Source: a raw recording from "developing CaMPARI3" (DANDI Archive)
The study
CaMPARI is a fluorescent calcium sensor that violet light converts permanently from green to red while calcium is high; its fluorescence also dims reversibly on binding calcium. The authors expressed CaMPARI1 and candidate variants in mice with viral vectors and compared them by two-photon imaging of the living visual cortex.

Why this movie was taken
To record CaMPARI1 variant 15 in mouse phpV15-3 (P60, PHP.N virus injected retro-orbitally) during visual stimulation, type and timing not stored. 950 nm excitation, 140 µm deep by the recording's name. Left: fluorescence (darker when calcium rises). Right: same area, each pixel's fall below its 85th percentile in this clip, in noise units, 1 (black) to 10 (white). Clip 0 to 59.6 s, 150 frames about 0.4 s apart, each averaging 12 raw frames; a 172x172 px crop of a 512x512 field, enlarged 2-fold and smoothed in time and space. Crop and excerpt were chosen using the authors' traces, so not a random sample. No motion or bleaching correction; faint flickering mottle is noise, and movement, bleaching, stray light or vessel shadows can also show on the right. Scale not recorded; orientation may be rotated or mirrored.

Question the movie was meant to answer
Does this variant's fluorescence change over time during visual stimulation, and if so where and when?

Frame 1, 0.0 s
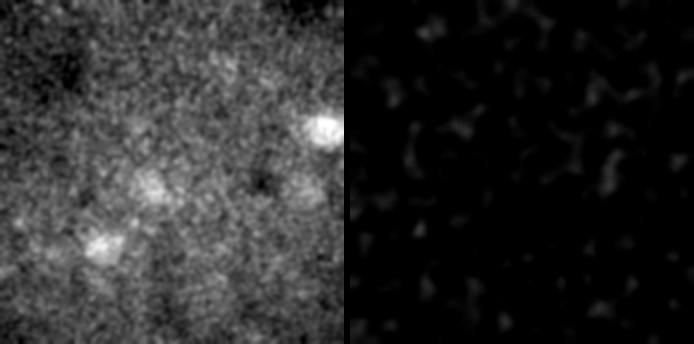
These are neurons in the visual cortex of a living adult mouse, probably upper layer 2/3 given the nominal 140 µm depth. A virus delivered through the bloodstream has made them express CaMPARI1 variant 15. Four cell bodies stand out, two bright and two fainter, and the unequal brightness probably reflects different sensor levels, though resting calcium or focal depth could contribute. The grainy glow between them is most likely neuropil, the mesh of sensor-filled dendrites and axons too fine to resolve. The small dark gaps may be blood vessels or cells without sensor.

When a visual input makes such a neuron fire, voltage-gated channels admit calcium, which binds the sensor's calmodulin domain and dims the fluorescence. Pumps and exchangers then clear the calcium and the signal recovers. An active cell should therefore darken on the left and light up on the right, so this reversible dimming can test the variant without any violet light.

At this moment the labelled cells look close to their unbound, bright state. The dimming map holds only faint scattered mottle, none of it filling a soma, so there is no sign yet of a calcium rise. Whether a stimulus is on is unknown.

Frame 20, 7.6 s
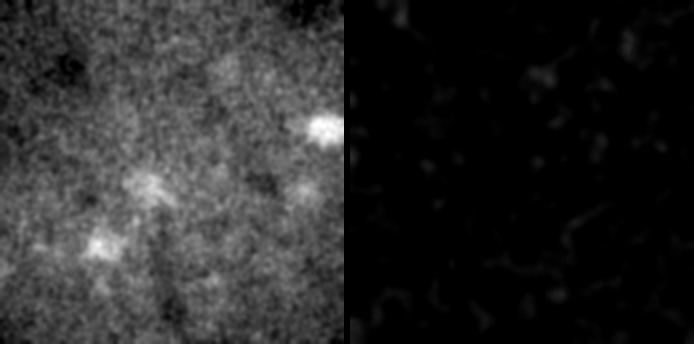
The neurons stay fairly quiet by this measure: over these 7.6 s three of the four somata and the neuropil remain near their brightest level, with shared swings of only 2 to 4%. Most weak patches in the dimming map change place from moment to moment and are no stronger than noise.

The fainter right-hand soma is a possible exception. From about 0.8 to 4.4 s it sits some 7% lower, relative to the field, than at the start or end of this interval. A modest, lasting calcium rise could do that, but the cell is small and faint, and the change is only at the edge of what noise produces. The other cells are not necessarily silent: one or a few spikes admit little calcium, and their dimming could be lost here.

A dark, elongated gap running through the neuropil below the central cell persists throughout. Its shape suggests a blood vessel, where plasma and red cells carry no sensor, more than an unlabelled soma. The tissue moves sideways by less than one original pixel, so a later dimming confined to one soma would be easier to credit to calcium.

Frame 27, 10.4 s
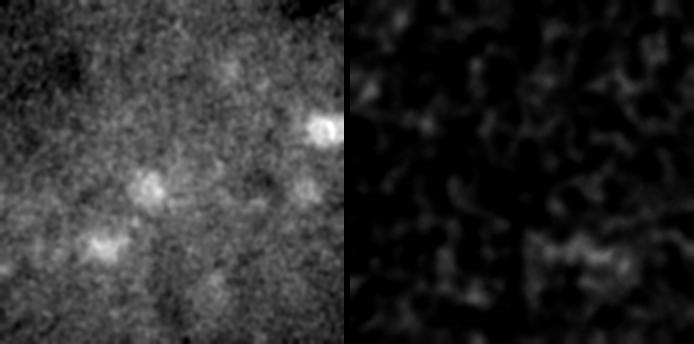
The neurons and neuropil dim together for the first time. Between 9.2 and 10.4 s the field loses about 7% of its signal above the estimated dark level, and the brightest, lower-left and fainter right-hand somata fall with it, while the central soma changes little. Dimming is deepest in the neuropil below the right-hand cells, where small spots at 8.4 to 8.8 s grow into an irregular band by 10.4 s.

Calcium entering many dendrites and axons could do this: in layer 2/3 of mouse V1, neuropil calcium signals are coherent over at least 200 µm (PMC5519560). Blood is a serious rival, because in V1 expressing plain GFP, which does not report calcium, visual gratings also lower two-photon fluorescence (PMC12119086). A change in laser power could dim the whole field but would not favour one band.

The cells keep their places, and their outlines vary no more than the image grain allows, so no shift of the brain is evident, although a slight loss of focus could escape notice. No labelled soma dims distinctly from the field.

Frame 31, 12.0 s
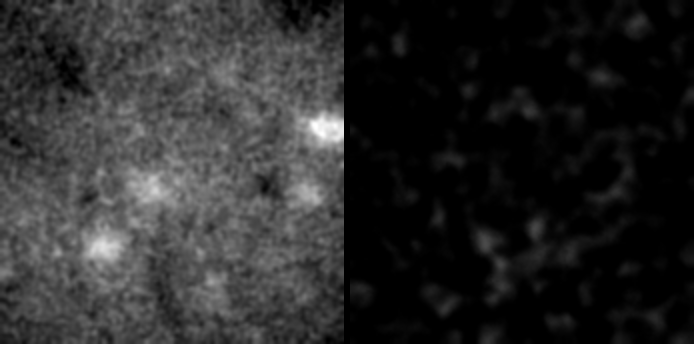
The shared dimming partly lifts. The field recovers from about 7% below its bright level at 10.4 s to about 3% below by 11.6 s and then holds there, and the neuropil band below the right-hand cells fades with it: still strong at 10.8 s, broken into spots by 11.2 to 11.6 s, faint by 12.0 s.

Calcium clearance from dendrites and axons over a second or so could produce this recovery, and so could blood volume or absorption relaxing. The movie cannot separate them. The somata stay in place and their outlines do not change beyond the grain, so the recovery needs no return from another depth.

The central soma goes the other way. It keeps its brightness through about 11.2 s and then falls roughly 5 to 6% by 12.0 s as its surroundings recover. A small delayed calcium rise is possible, but the cell only reaches the level of the field and does not drop below it, so its high level just before may be chance. No labelled soma shows a clear response.

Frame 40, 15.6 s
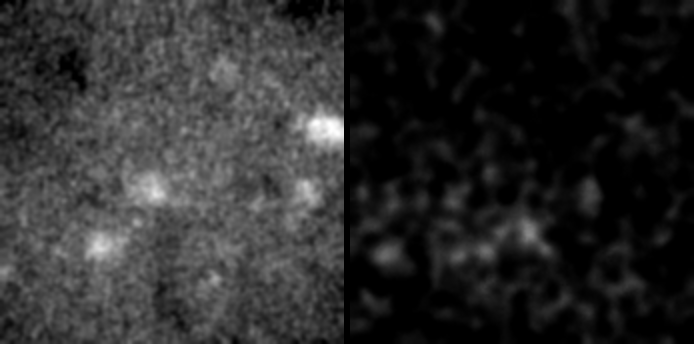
The lower-left neuron and the neuropil around it start to dim at the end of this interval. Until about 14.4 s that soma stays about 4 to 7% below its brightest level, close to the field. It then falls to about 12% below by 15.6 s, while the field as a whole loses about 6%. The neuropil between it and the vessel-like gap dims alongside, appearing by 15.2 s and strengthening by 15.6 s, with another patch on the cell's far side.

Calcium entering the cell and nearby dendrites and axons would give this local, growing loss. Blood absorbing light over the same patch could look similar. The cells hold their positions and outlines, which weakens movement as an explanation, and the fainter right-hand soma is relatively bright at this time, so the dimming is not equal everywhere.

The central soma is more ambiguous. It lies about 5 to 6% below the field at 14.0 to 14.4 s and is back by 15.2 s. A brief calcium rise is possible, but noise alone often gives a dip of that size.

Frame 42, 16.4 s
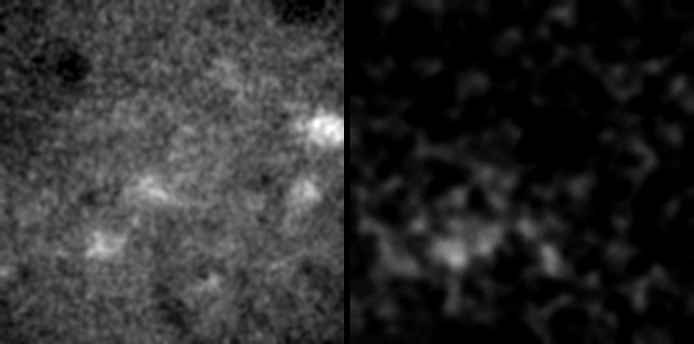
The lower-left neuron dims as a whole, the first soma response in this movie to stand clear of noise. It falls from about 12% below its bright level at 15.6 s to about 19% below at 16.4 s, when the adjacent neuropil is down about 15% and the whole field about 7%. Nearly every part of the soma fades together, and the cell keeps its place and outline.

This is what a calcium rise in this sensor should look like: action potentials open calcium channels, calcium binds the sensor and its fluorescence drops within about a second. The dimmed neuropil, which extends toward the central soma, could be the cell's own processes and active neighbours. The loss of light from the soma is larger than neuropil glow lying over it would explain.

Calcium is still an inference. Blood in a vessel above could shade cell and neuropil together, and a slight local defocus cannot be ruled out. A general shift in depth is unlikely, because the brightest and fainter right-hand somata do not dim with this cell. The central soma follows its surrounding neuropil. The faint oblique line below the right-hand cells is no stronger than the image grain.

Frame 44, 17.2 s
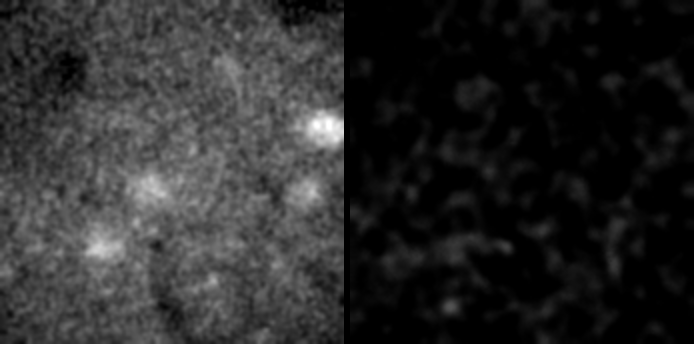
The lower-left neuron brightens again, as expected if pumps and exchangers are clearing calcium from it. Its loss shrinks from about 19% at 16.4 s to 16% at 16.8 s and 11% at 17.2 s. The surrounding neuropil recovers over the same 0.8 s, from about 15% to 8% below its bright level, and the field from about 7% to under 5%. The dimming patch over the cell shrinks to a weak residue by 17.2 s.

The cell's position and outline stay within the grain of the image while it fades and returns, so the recovery does not depend on the brain sliding back to an earlier depth. Recovery of cell and neuropil together also fits blood volume returning to normal, so the joint timing does not decide between calcium and absorption. If it is calcium, the pace reflects both clearance and the sensor's own release of calcium, which is slow in the original CaMPARI (PMC6202339).

No other labelled soma shows a response of its own during these frames.

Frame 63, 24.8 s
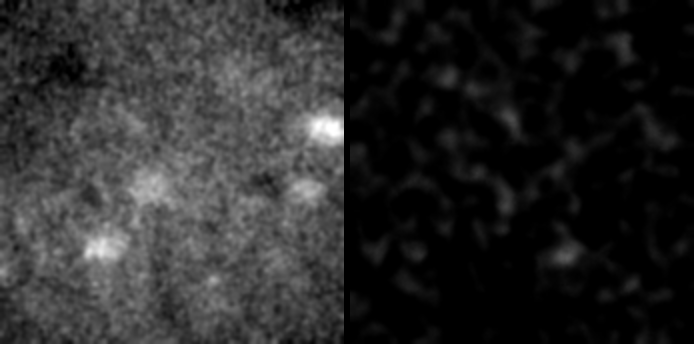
The lower-left neuron completes its recovery, reaching its bright level again by 18.0 s, so its dimming lasted about 3 s from onset to return. A transient of that length fits a burst of firing followed by calcium clearance, and the full return rules out bleaching as its cause.

The field then alternates gently. Neuropil and somata dim by about 3 to 4% near 19, 21 and 24 s and recover between, roughly 2.5 s apart. Shared neuropil activity, repeated stimuli, blood flow or breathing could set such a pace, but three cycles are too few to call it a rhythm. No soma shows a strong dimming of its own. The lower-left soma's small dip around 21 s occurs with one of these field-wide dips, so it is not evidence of separate firing.

At 24.8 s a compact patch stands out in the neuropil between the central and right-hand somata. It lies where the earlier neuropil band was strongest at 8.8 to 10.4 s. A recurrent local calcium rise in dendrites or axons is possible, but the patch is small and noise could explain it.

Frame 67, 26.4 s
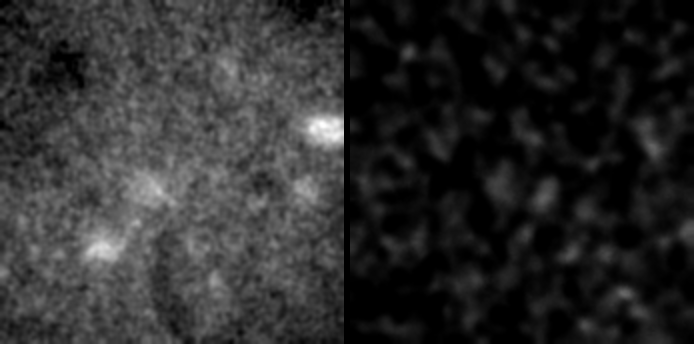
The neurons and neuropil lose brightness together at the end of this interval. The field first rises to within about 1% of its bright level at 25.6 s, then falls to about 8% below by 26.4 s. All four somata drop in the same 0.8 s, by roughly 6 to 12%, so the dimming over the central soma and the neuropil beside it is part of a change shared across the field.

A quick, shared drop could come from calcium entering many dendrites, axons and cells at once, as when visual input or arousal drives the local network. Blood absorbing more light or a dip in laser power would also dim everything in proportion. The somata keep their positions and outlines within the grain, so a shift in depth is not needed, though slight defocus is not excluded.

No cell falls distinctly further than the rest, so individual firing is not established. The neuropil patch seen at 24.8 s weakens and shrinks by 25.6 s, before the shared drop begins, and gains little support as a calcium event.

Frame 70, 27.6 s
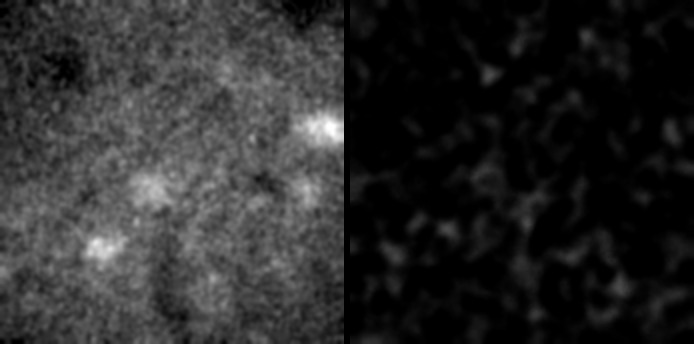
The shared dimming reaches its deepest point and half recovers. The field is about 9 to 10% below its bright level at 26.8 s and about 5% below by 27.6 s, with upper and lower neuropil affected almost equally. The four somata dim and recover with it, and none drops more than about 2% further than the field as a whole.

That uniformity is informative. Somata and neuropil lose light in about the same proportion, as expected from a common change in absorption or excitation, or from calcium rising widely across the network. It is not what one neuron's burst would give. The cells do not move or change outline beyond the grain, so displacement is not shown. The dark gaps change little in absolute brightness, which argues against stray light being added or removed.

One small patch in the neuropil below the right-hand cells outlasts the rest, still visible at 27.2 s and weak by 27.6 s. Local calcium in dendrites or axons is possible, but smoothed noise could explain it equally well. No labelled soma shows a convincing response of its own.

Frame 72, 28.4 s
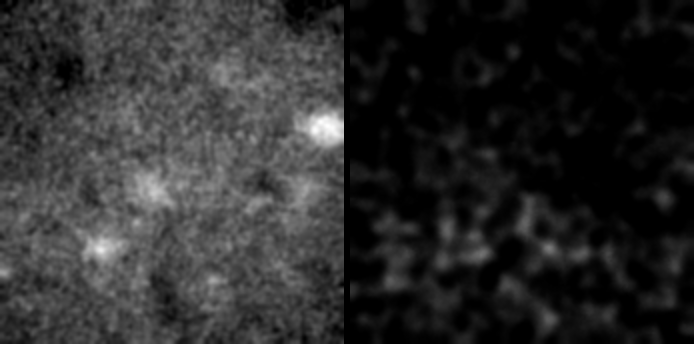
The lower-left neuron and the lower neuropil dim together again, in much the same region as at 16.4 s. The cell falls from about 6% below its bright level at 27.6 s to about 13% below by 28.4 s, and the neuropil around it from about 4% to 10%, while the upper neuropil stays quiet. Faint patches at 27.6 s spread into a broken band by 28.4 s.

A second calcium rise in this cell and nearby processes would explain why the same region dims again. A vessel above the region, absorbing more light each time it widens, would also return to the same place. The cells keep their positions and outlines within the grain, which makes a depth shift a poor explanation for a local loss.

The event is weaker than the first. The soma lies only about 7% below the field as a whole, which noise sometimes produces, so the cell's firing is not established on this dip alone. The fainter right-hand soma also darkens slightly, but it is small and noisy. How quickly the region recovers should show whether this is again a brief transient.

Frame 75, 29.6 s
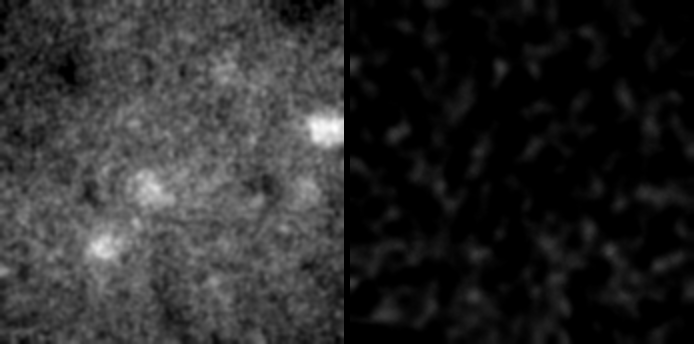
The lower-left neuron and the lower neuropil recover over about a second. The cell is lowest at 28.8 s, about 13 to 14% below its bright level, then reaches about 10% below at 29.2 s and 6% at 29.6 s. The neuropil around it follows, and the broken band thins to scattered traces.

The dip and return have nearly the time course of the 16.4 s event, at smaller size, so the same process probably acts twice in this region. Calcium entry and clearance would fit, and so would a brief widening of a vessel above. The somata stay in place and keep their outlines within the grain, so a return from another depth is not needed.

The fainter right-hand soma reaches its lowest level slightly later, about 15% below its bright level at 29.2 s, while the neuropil around it has lost only about 3%. That is the pattern a single firing cell would give, but dips of this size are common by chance in so small and faint a cell. No second labelled soma shows a convincing response.

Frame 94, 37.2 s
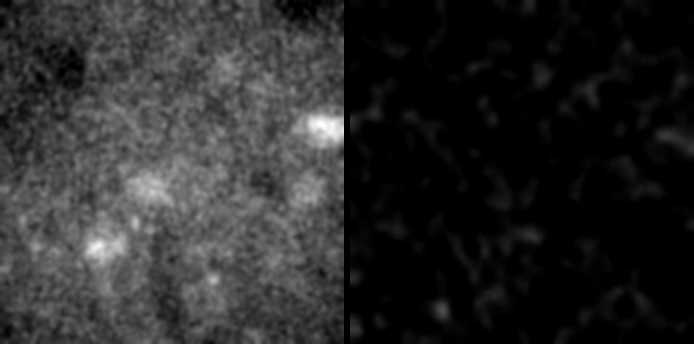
The neurons and neuropil return close to their brightest level and then fluctuate mildly, with no sustained response. By 31.6 to 32.0 s the field is fully recovered and the lower-left and brightest somata are near their maximum. Shared dips of about 5 to 6% follow at 33.2 and 35.6 s, the first stronger in the upper neuropil, and each recovers within about 1.5 s. The mild loss could be calcium shared across many processes, or blood and excitation changes. The full recovery before it shows that the earlier dimming was not bleaching.

Two weak patches touch somata. One lies near the edge of the fainter right-hand soma at 36.0 s and has gone by 37.2 s. The other, a streak, crosses the lower side of the brightest soma at 37.2 s, when that cell is about 4 to 5% below the field. A small calcium rise is possible there, but noise often gives as much. The cells hold their positions and outlines within the grain. If the dimming grew to fill the brightest soma while its outline held, firing would become more credible.

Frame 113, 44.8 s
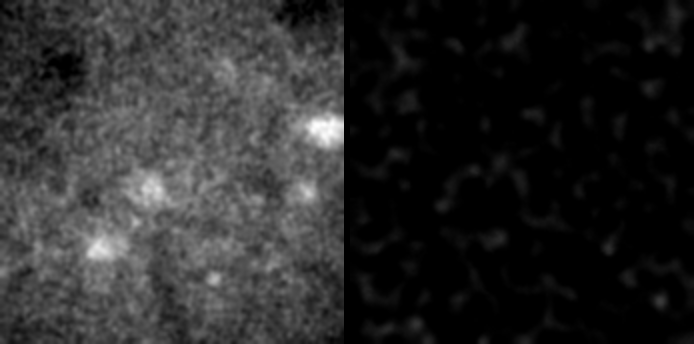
The brightest neuron stays slightly dim for longer than its neighbours, but not clearly enough to be called a response. From about 36.8 to 40 s it lies 2 to 5% below the field, with a compact patch over it at 38.4 s, and it is level again by 40.8 s. A weak, drawn-out calcium rise could do this. Noise produces a dip this long and deep often enough, however, and the patch never covers the cell evenly.

Around 42 s the whole field loses about 6% and weak dimming spreads over it. The fainter right-hand soma falls furthest, to about 16% below its bright level, while the neuropil around it loses about 10%. Firing in that cell is possible, but the extra loss is within its usual noise. Shared calcium in the neuropil, blood absorption or excitation could cause the common part.

The field brightens again by 44.8 s and all four somata are still in place. Their outlines change no more than the grain of the image, so no depth shift is evident.

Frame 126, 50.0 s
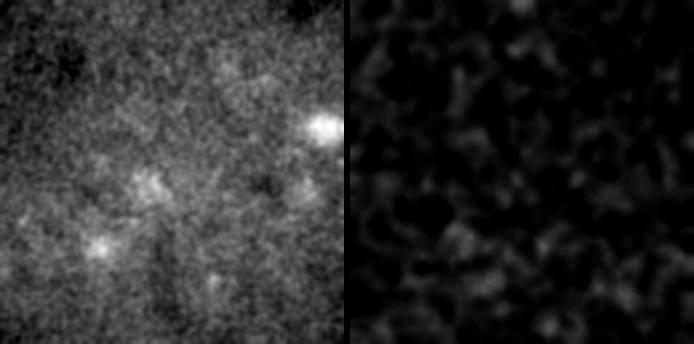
The neurons and neuropil first return to the brightness of the opening seconds, then dim together. From 45.2 to 48.8 s the field is at or just above its usual bright level, the dimming map is almost empty and no soma shows a calcium rise. Because the field regains its starting level near 46.8 s, the loss before it was reversible, not bleaching of the sensor.

The fall begins at about 49.2 s and reaches 7% by 50.0 s, with all four somata following. It is deeper in the lower neuropil and over the lower-left soma, which loses about 13%, some 6% more than the field. This is the same region that dimmed at 16.4 and 28.8 s. A repeated calcium rise there, or repeated shading by a vessel above, could explain the recurrence.

The extra loss in the lower-left soma is within what noise can give, so firing is not established from this dip. The cells keep their positions and outlines within the grain, so a depth shift is not needed for either the shared or the local part.

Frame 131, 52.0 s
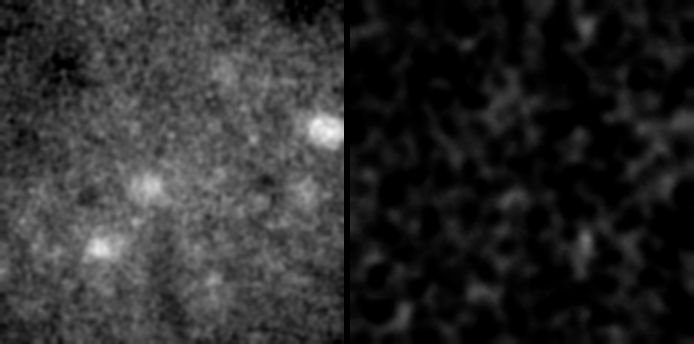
The shared dimming deepens, partly recovers and returns. The field is about 8% below its bright level at 50.4 s, 5% below at 51.6 s and again 8% below at 52.0 s. The lower-left neuron follows the first dip most strongly, reaching about 14% below at 50.4 s, while the neuropil around it is about 8% down, and it brightens again by 51.6 s.

The recovery within a second or so would fit calcium clearance in that cell and nearby processes, as it would a vessel relaxing. The lower-left soma does not change position or outline beyond the grain, so displacement is not the simpler reading. Its excess over the field, about 6%, is still within noise.

The second dip, at 52.0 s, is more general. It includes a streak in the neuropil below the right-hand cells and about 10% over the brightest soma, but the neuropil around that soma is down just as much, so the cell shows nothing of its own. Shared calcium, blood or excitation could all contribute to the common loss.

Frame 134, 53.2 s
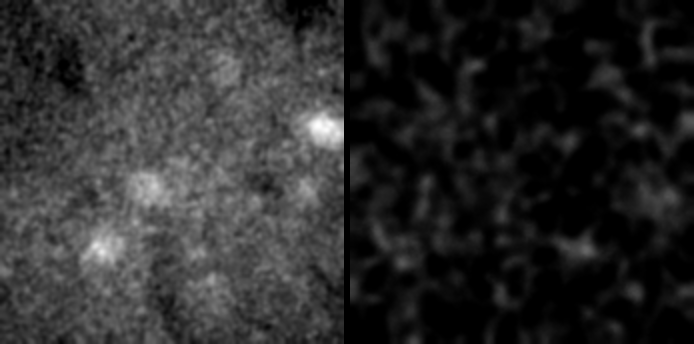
The fainter right-hand neuron dims as a whole and is the next-best candidate for a calcium response after the lower-left cell at 16.4 s. It falls to about 21% below its bright level at 52.4 s and is still 18% below at 53.2 s, while the neuropil around it is about 10% down. Calcium entry during a burst would produce this. Part of the loss is shared, since the whole field is nearly 10% below its bright level at 52.4 s. The remaining 10% is at the edge of what noise gives in so small and faint a cell, so firing is possible but not secure.

The neuropil streak below the right-hand cells peaks at 52.4 s, as strong as any patch so far, then weakens and spreads sideways by 53.2 s. A brief local calcium rise in a neurite fits its compact form. Noise or a passing change in focus could also produce it.

The somata keep their positions and outlines within the grain, and the central soma loses no more than the field, so a general shift in depth is not apparent.

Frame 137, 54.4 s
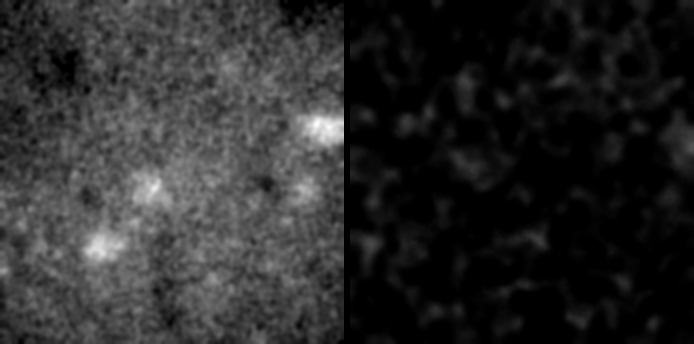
The fainter right-hand neuron recovers, from about 18% below its bright level at 53.2 s to about 7% below by 54.4 s, when it is level with the field again. Return within about 2 s of the low point fits calcium being cleared after a short burst, and it shows that the dimming was not bleaching. The field itself recovers only from about 7% to 5% below over the same time, so the cell regains more than its surroundings do.

This strengthens the case for a response in that neuron a little, but its size remained close to the noise for a cell this faint. Its position and outline do not change beyond the grain, so a slide back from another depth is not needed.

The brightest soma does not share the recovery. It stays about 8 to 9% below its bright level and is some 3 to 4% below the field by 54.4 s, with a weak patch on its outer side. Sustained calcium is possible, but a difference this small is well within noise.

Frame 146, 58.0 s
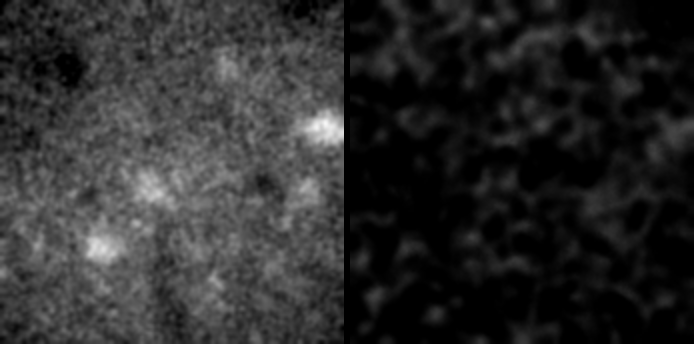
The brightest neuron remains slightly dim, though no more than its surroundings. From 54.8 to 56.0 s it is about 10% below its bright level, with a patch that lies first on its outer side and then over its middle. The neuropil around it is down by as much. It partly recovers by 57.2 s and dims again, to about 11% below, by 58.0 s. Sustained firing would be expected to separate the cell from its neuropil, and here it does not, so local neuropil calcium or blood shading that whole patch explains it at least as well.

The field follows a similar course, about 4% below its bright level at 56.8 s and 7 to 8% below at 58.0 s, with the upper neuropil more affected than the lower. The lower-left neuron goes the other way and stays a little brighter than the field.

All four somata keep their positions and outlines within the grain, so no depth shift is evident. No soma shows a response of its own.

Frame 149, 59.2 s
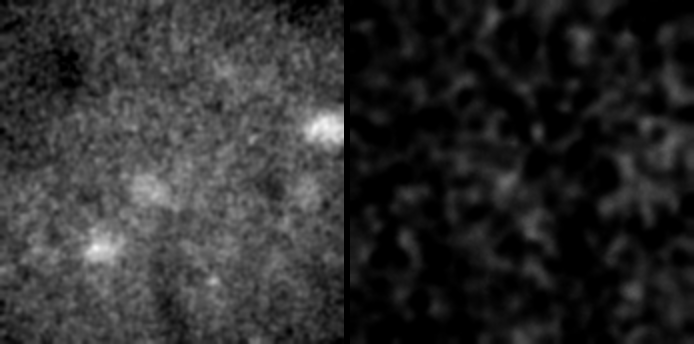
Three labelled neurons and much of the neuropil dim together near the end of the clip. The field falls from 7 to 8% below its bright level at 58.0 s to about 9% at 59.2 s. By then the fainter right-hand soma is about 18% below its bright level, the central soma 13% and the brightest soma 10%. The lower-left soma is down only about 6% and is the exception.

Calcium entering many cells and processes at once, for example during arousal or visual drive, could dim several neurons together. Blood absorption or weaker excitation could produce the shared part. The neuropil around the brightest soma is dimmer still, so that cell shows nothing of its own, and the central soma falls only 2 to 3% below the field. The fainter right-hand soma exceeds the field by about 7%, within its noise.

The cells keep their positions and largely keep their outlines, so a slide in depth is not established. This shared fall gives no single-cell response to compare with the lower-left neuron's whole-soma dimming at 16.4 s, which remains the clearest.

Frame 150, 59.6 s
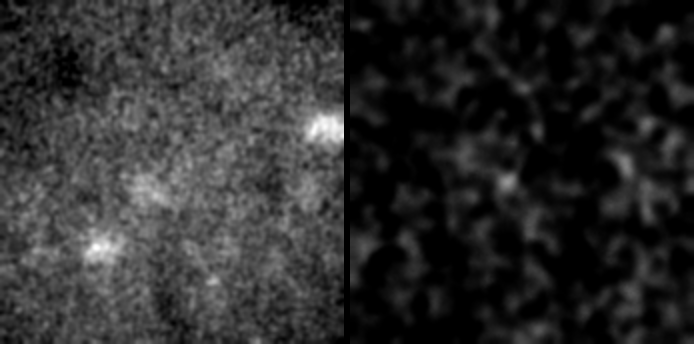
The fainter right-hand and central neurons remain dim as the clip ends, while the field as a whole has stopped falling, at about 9% below its bright level. The right-hand soma is about 20% below its own bright level and the central soma about 13%. The lower-left and brightest somata recover slightly, so the four cells are no longer changing together.

A calcium rise in the right-hand neuron could explain its extra loss of about 10%, and a smaller rise the compact patch over part of the central soma. But the last frame has no later frames to be smoothed with and is noisier than the rest, both differences are within noise for these cells, and no recovery can be seen. Firing is therefore not established in either.

The crescent of dimming beside the right-hand neuron's dark gap lies in neuropil. Local calcium, noise or a slight change in focus could produce it. The cells have not moved, so nothing shows that the brain is sliding in depth.

